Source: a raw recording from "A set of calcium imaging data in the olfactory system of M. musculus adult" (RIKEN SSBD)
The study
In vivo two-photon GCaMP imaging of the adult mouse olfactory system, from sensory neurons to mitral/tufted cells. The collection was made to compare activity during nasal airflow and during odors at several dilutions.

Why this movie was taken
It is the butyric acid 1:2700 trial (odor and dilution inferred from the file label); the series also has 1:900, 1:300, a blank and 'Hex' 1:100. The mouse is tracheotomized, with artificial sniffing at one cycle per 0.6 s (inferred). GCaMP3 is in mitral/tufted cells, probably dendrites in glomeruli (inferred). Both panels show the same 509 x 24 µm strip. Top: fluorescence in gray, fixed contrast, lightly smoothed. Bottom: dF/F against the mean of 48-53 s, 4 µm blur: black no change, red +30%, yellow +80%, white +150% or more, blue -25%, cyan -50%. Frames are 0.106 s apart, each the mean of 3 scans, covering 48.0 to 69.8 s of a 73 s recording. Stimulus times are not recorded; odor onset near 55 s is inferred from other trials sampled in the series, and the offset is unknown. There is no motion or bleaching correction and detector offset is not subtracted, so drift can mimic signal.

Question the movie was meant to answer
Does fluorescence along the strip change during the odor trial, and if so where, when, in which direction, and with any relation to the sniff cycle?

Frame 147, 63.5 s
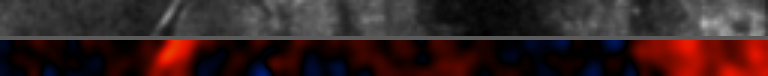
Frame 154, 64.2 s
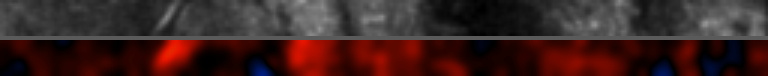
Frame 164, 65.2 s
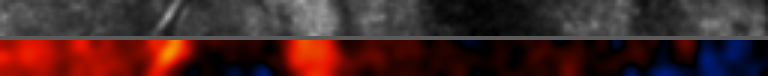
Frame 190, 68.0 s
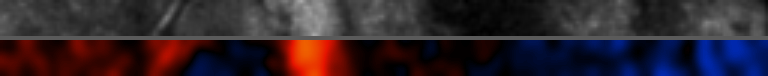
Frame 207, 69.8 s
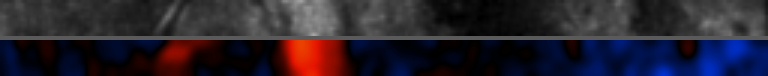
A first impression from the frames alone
Sniff-pulsed excitation returns about 3 s after the probable odor offset, strongest in a glomerulus that had already adapted. Seen: the narrow patch fell to or below baseline by about 61-63 s. It then climbed from about 63.9 s to sniff crests of about 70% at 66.6 s and was still raised and pulsing at 69.8 s. The first segment returned more weakly, about 16% at 64.7 s and then 20-28%, and faded earlier. At odor onset the first segment led; in the return the narrow patch leads. The tissue between them, which also rose at onset, does not return. From the notes: similar returns follow 1:900, 1:300 and 'Hex' but not the blank, and for the narrow patch they start about 1 s later at the two higher butyric doses. Inference: airflow gain may rebound after inhibition, sensory input may recover from adaptation or block, or odor may leave the nose slowly. A dose-dependent delay would fit recovery from a dose-dependent block or residual odor falling into an effective range.

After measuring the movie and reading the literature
Smell centres fall silent, then pulse again
In one mouse, in all four smell trials and not in the one no-smell trial, two spots in the brain's first smell centre went quiet and then, about two to four seconds after the smell probably ended, pulsed again with each artificial sniff.

No valve trace, odor sensor, sensory-axon imaging, airflow stop or repeat trial exists here, so the return can be shown but its cause cannot.

What is seen: two glomerular regions answer odor hard at onset, adapt, go quiet, and pulse again with the artificial sniff after the probable odor end. This occurs in 4 of 4 odor trials in both regions and in 0 of 1 blank, at three thresholds. At 1:2700 the narrow patch falls to -6%, then crests at 62% at 66.6 s and remains near 32%; segment 1 returns more weakly and fades; the tissue between stays flat. All come from one mouse and one field.

The first reader's ranking is not general: segment 1 equals the patch at 1:900 and exceeds it in Hex. A further region, suppressed by odor, also rises afterward, without a gap. Butyric delays rise with dose at fixed thresholds, but a noise-based threshold gives one tie, and there is one trial per dose.

In the gap, pulses are smaller than clean-air pulses in 8 of 8 region-trials, strongly in 6. Return pulses reach 1.8 to 7.5 times clean-air size. Four region-trials have late-odor pulses clear enough for timing: the return is timed differently in three and identically in one, the narrow patch in Hex. Five of eight returns stay 53-77 degrees earlier than clean air; three end near it. A dose order in phase survives only in the narrow patch; for segment 1 it vanishes against a same-window reference.

Averaging three scans slightly smooths a 0.6 s pulse and cannot create a gap and return (inference). The dF/F projection uses a fixed pre-odor baseline, and the gray panel shows the same return. The excerpt cuts off the end of several returns. Motion is at most 0.33 pixel; a depth shift is unlikely but not excluded.

I favor recovery of adapted input with odor still leaving the nose (0.45). A published artificial-inhalation study ascribes small after-odor transients to incomplete clearance. Against it, the right glomerulus's phase moves the wrong way, and phase order is incomplete. Amplified airflow drive (0.27) and bulb-circuit OFF excitation, known in mouse juxtaglomerular cells (0.18), remain open.

Post-odor activity is a known kind. The quiet gap followed by enlarged sniff pulses in adapted glomeruli was not found in the passages opened; the source paper could not be read. Deciding test: stop nasal flow, or flush clean air under a PID, just after odor, with repeats at each dose.

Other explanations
1. Rebound of airflow-driven drive without odor. For: 3 of 8 region-trials end within about 21 deg of clean-air phase; clean-air pulse is reduced in the gap (8 of 8). Against: 5 of 8 stay 53-77 deg early; a synthetic clean-air pulse growing at the observed rate is recovered within 26 deg, so growth does not explain the shift. Altered calcium or circuit gain could still shift phase. 0.27.
2. Bulb-circuit OFF excitation or release from lateral inhibition. For: OFF neurons are known in the mouse juxtaglomerular layer (PMC3578271); the x 365-410 region, suppressed in odor, rises right after it. Against: in Hex the return begins with the right glomerulus already at baseline. 0.18.
3. Second odor release from the line. For: timing unlogged. Against: delay differs by region and butyric dose; the between-tissue and x 550-628 do not respond. 0.07.
4. Motion, focus or display. Against: checks, blank. A depth shift is not fully testable in a 24 µm strip without a static dye. 0.03.

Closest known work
Nearest opened: PMC6597857, mouse bulb with artificial inhalation; small transients right after odor, ascribed to incomplete clearance. Same: inhalation-linked activity after odor. Left as new: a quiet gap, then pulses larger than clean-air pulses, in glomeruli that responded at onset and adapted.
PMC3578271 (opened): juxtaglomerular OFF neurons timed from odor end. Same: post-odor excitation. Differs: other cells, no sniff pulses or onset-adapted glomeruli in passages read.
PMC4585128 (opened): M/T GCaMP2 glomeruli habituate peripherally and recover over minutes. Differs: probed with new odor, no spontaneous return in passages read.
PMC5960692 (opened): Drosophila post-odor patterns differ from odor patterns despite a nearly rectangular PID pulse. Differs: insect, no sniffing.
PMC5890244, PMC7335155, PMC3027679, PMC12236928 (opened): keyword reads found no such result; not read in full.
PMC3761593 (recalled as a mouse odor-afterimage study; unavailable): lead only.

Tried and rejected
Dose-ordered phase in both regions: withdrawn for segment 1 after same-window referencing; kept only for the narrow patch, 1:2700 versus the higher doses. Drift toward clean-air phase in every case: fails for narrow at 1:2700 (flat) and Hex (moves away). Return always off the odor phase: fails for narrow in Hex. Return strongest in narrow patch: fails at 1:900 and Hex. Washout through a blocking concentration: insufficient at 1:2700 and Hex, still open at 1:900 and 1:300. Frequency error of 0.003 Hz moves phase by about 15 deg; half-region splits agree within 20 deg in the first return window; detrending order changes it by at most 7 deg in the odor trials. Reference regions themselves wander up to 40 deg after odor onset, so smaller phase differences are not claimed. Gray-panel dF/F runs higher than colour-panel; the latter is used for sizes unless marked.

